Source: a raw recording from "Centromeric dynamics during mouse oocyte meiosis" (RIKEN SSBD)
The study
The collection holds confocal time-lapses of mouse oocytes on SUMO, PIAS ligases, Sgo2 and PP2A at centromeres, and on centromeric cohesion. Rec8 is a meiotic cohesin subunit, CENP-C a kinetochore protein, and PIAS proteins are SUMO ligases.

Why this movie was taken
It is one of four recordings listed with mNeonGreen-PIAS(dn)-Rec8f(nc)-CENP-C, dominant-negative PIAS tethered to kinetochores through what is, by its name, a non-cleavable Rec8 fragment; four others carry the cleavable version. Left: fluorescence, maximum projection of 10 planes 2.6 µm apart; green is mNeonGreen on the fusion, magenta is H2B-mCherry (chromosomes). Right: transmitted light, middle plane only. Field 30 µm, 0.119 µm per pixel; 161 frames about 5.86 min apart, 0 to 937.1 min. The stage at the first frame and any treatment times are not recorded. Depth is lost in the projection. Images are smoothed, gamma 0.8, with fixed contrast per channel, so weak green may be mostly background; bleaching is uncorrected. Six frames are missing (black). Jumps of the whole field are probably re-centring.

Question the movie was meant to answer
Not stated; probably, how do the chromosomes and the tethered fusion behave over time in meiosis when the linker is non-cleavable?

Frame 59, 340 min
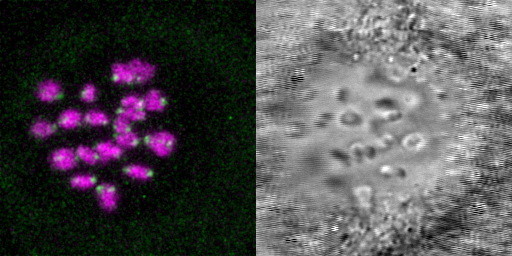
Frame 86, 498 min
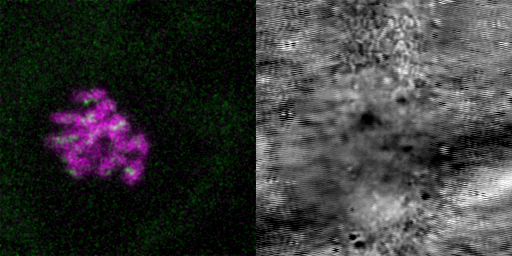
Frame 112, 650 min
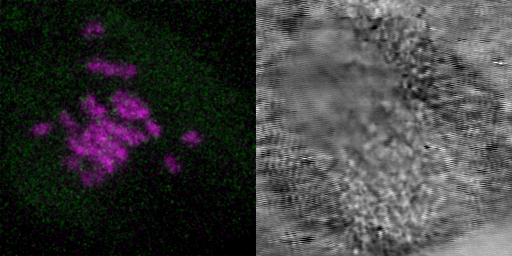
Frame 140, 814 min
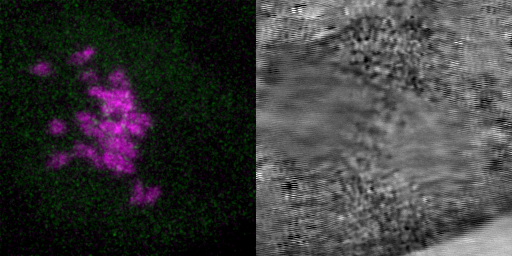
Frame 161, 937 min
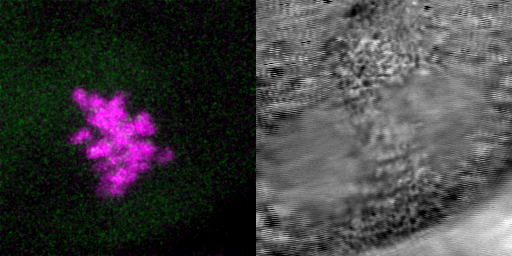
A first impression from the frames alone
Isolated chromosomes fall to half their chromatin as the meiosis II spindle begins to act, suggesting early loss of sister cohesion. Seen: until about 545 min (frame 94) the separate chromosomes were mostly rods with about half a bivalent's H2B-mCherry. From 568 min (frame 98) the separate bodies are smaller, hold about a quarter, and scatter on both sides, while the whole-set signal barely changes. Known: centromeric Rec8 should keep sisters paired until meiosis II anaphase, and REC8 degradation scatters single chromatids. Inference: protection survived anaphase I at least partly, and residual cohesion gave way when microtubules began to pull. Kinetochore-tethered dominant-negative PIAS is a candidate cause, but one movie cannot attribute it.

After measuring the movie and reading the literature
Egg chromosomes split into single halves too early
In this mouse egg, whose chromosomes carry a disabled SUMO-attaching enzyme at their centromeres, pieces with about half a chromosome's DNA began to scatter about two hours after the first division, when sister copies should still be paired, as in two of three other eggs given the same protein.

After meiosis I a mouse egg should keep dyads, sisters joined at the centromere, until fertilization. This oocyte carries dominant-negative PIAS tethered to kinetochores. Homologues part at about 420 min and the egg's set passes through a compact telophase mass.

What could not be shown comes first. No dyad was followed through its split. There is no Rec8 or microtubule marker, and no untethered or uninjected control. Before the change only 16 body-frames could be sized, a few bodies were already small, and some were touching pairs. Whether sisters were still linked then, or only adjacent, is open.

Seen. The set disperses from about 515 min, with separate bodies at a median 0.056 of its H2B. From 551-568 min they hold 0.026, while the total falls 11%. Bivalents measured the same way give 0.049 against an expected 0.050. Up to seven bodies at once are lighter than all but about four mouse dyads. In 27 of 35 scatter frames their summed mass is below the smallest possible dyads, clearly so in 18, against 0 of 7 bivalent frames. Eight frames still fit small dyads.

The maximum projection could mislead: dyads with sisters stacked in depth would also show half the area. They should then be as bright or brighter, but peak brightness falls to 0.77. Coarse planes could dim some bodies. The best reading is single chromatids, about seven clearly apart at most.

Repeats. In a matched window, 3 of 4 non-cleavable oocytes scatter small bodies at 2.1-3.1 per frame; the fourth, L20, shows 0.26 and the only readable cleavable oocyte 0.20. L4 and L1 pass the sum test in 5 of 10 and 5 of 23 frames. Three of four against none of one cannot establish a construct effect. Kinetochore green also nearly vanishes in this oocyte as singles appear, but persists in the two weak ones, which does not favour a persisting tether as cause.

Inferred. Blocked PIAS is a plausible cause, mainly from the literature. Spindle pulling cannot be tested here. Rec8 degradation in metaphase II eggs gives similar scatter, driven by microtubule dynamics when Rec8 is fully removed (PMC9858517), so pulling could explain dispersal without causing cohesion loss.

Source. The record has no text. PMC12436617 cites Ding et al. 2018 as showing that SUMO and PIAS maintain pericentromeric cohesin after anaphase I. That is very probably this dataset's paper, which I could not open. The main message is its conclusion; what is left is split timing in one oocyte.

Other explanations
1. Only small intact dyads stand apart: 5%. For: 8 of 35 frames fit, and small chromosomes may be freed first. Against: up to 7 bodies below 0.0375, 27 of 35 sums too low.
2. Projection or measuring artefact: 5%. A dyad with its sisters stacked in depth also shows half the area. Against: stacking should keep or raise peak brightness, but peak falls to 0.77 of the earlier value with area at 0.50, and bodies stay small over 60 frames. Bodies between planes 2.6 µm apart would look dim and could contribute.
3. Sisters already unlinked at telophase I and merely adjacent until the spindle disperses them: about 50%, against about 40% for the first reader's residual cohesion. Not separable; touching bodies over 0.075 and early small bodies leave it open.
4. Non-specific cause (phototoxicity, culture, overexpressed kinetochore fusion): 30%. For: occasional small bodies in cleavable L33, weak L20, no uninjected control. Against: 10-fold lower rate in L20 and L33 under similar imaging.
5. Precocious anaphase II: under 3%. Bodies scatter to both sides, and at 843-937 min most chromatin forms one plate with a few outliers.

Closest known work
Nearest conclusion: Ding et al. 2018 Curr Biol (no PMC copy found, not opened), known through PMC12436617 (opened, passages), which states that SUMO/PIAS maintains pericentromeric cohesin after anaphase I and itself shows many single sisters when separase stays active between divisions: same outcome, different cause.
Nearest opened paper for the behaviour: PMC9858517 (opened, passages): partial Rec8 degradation in metaphase II mouse eggs gives gradual sister separation, scatter and re-alignment; after full Rec8 removal, microtubule dynamics drive the scatter. Differs: acute Rec8 loss, not PIAS, and eggs already at metaphase II.
PMC12618256 (opened, passages): dose-dependent REC8 loss, up to 4 single chromatids in 1.5 h, threshold near 50% REC8.
PMC8629431 (opened, passages): centromeric REC8 cleavage ends co-orientation and protection after meiosis I.
PMC8013787 (opened, passages; abstract): meiosis II deprotection needs APC/C, not tension.
Left as new: at most the timing of mass halving relative to dispersal, in one oocyte.

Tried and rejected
Small-dyad selection: rejected in 27 of 35 frames, not in all. Sisters stacked in depth: made unlikely by the fall in peak brightness. Threshold and mask edge: halving holds at three thresholds and with expansion. Global H2B loss: -11% only. Unequal recording lengths: a matched window keeps the ranking. Green spots as a readout of cleavage: unusable, since they remain after anaphase I in cleavable L33 and fall in non-cleavable L7 and L4. L55: field follows the polar body. V shapes as proof of joined sisters: withdrawn, frame 93 body is too heavy. In frames 157-160 the polar body enters the field and slightly lowers fractions.

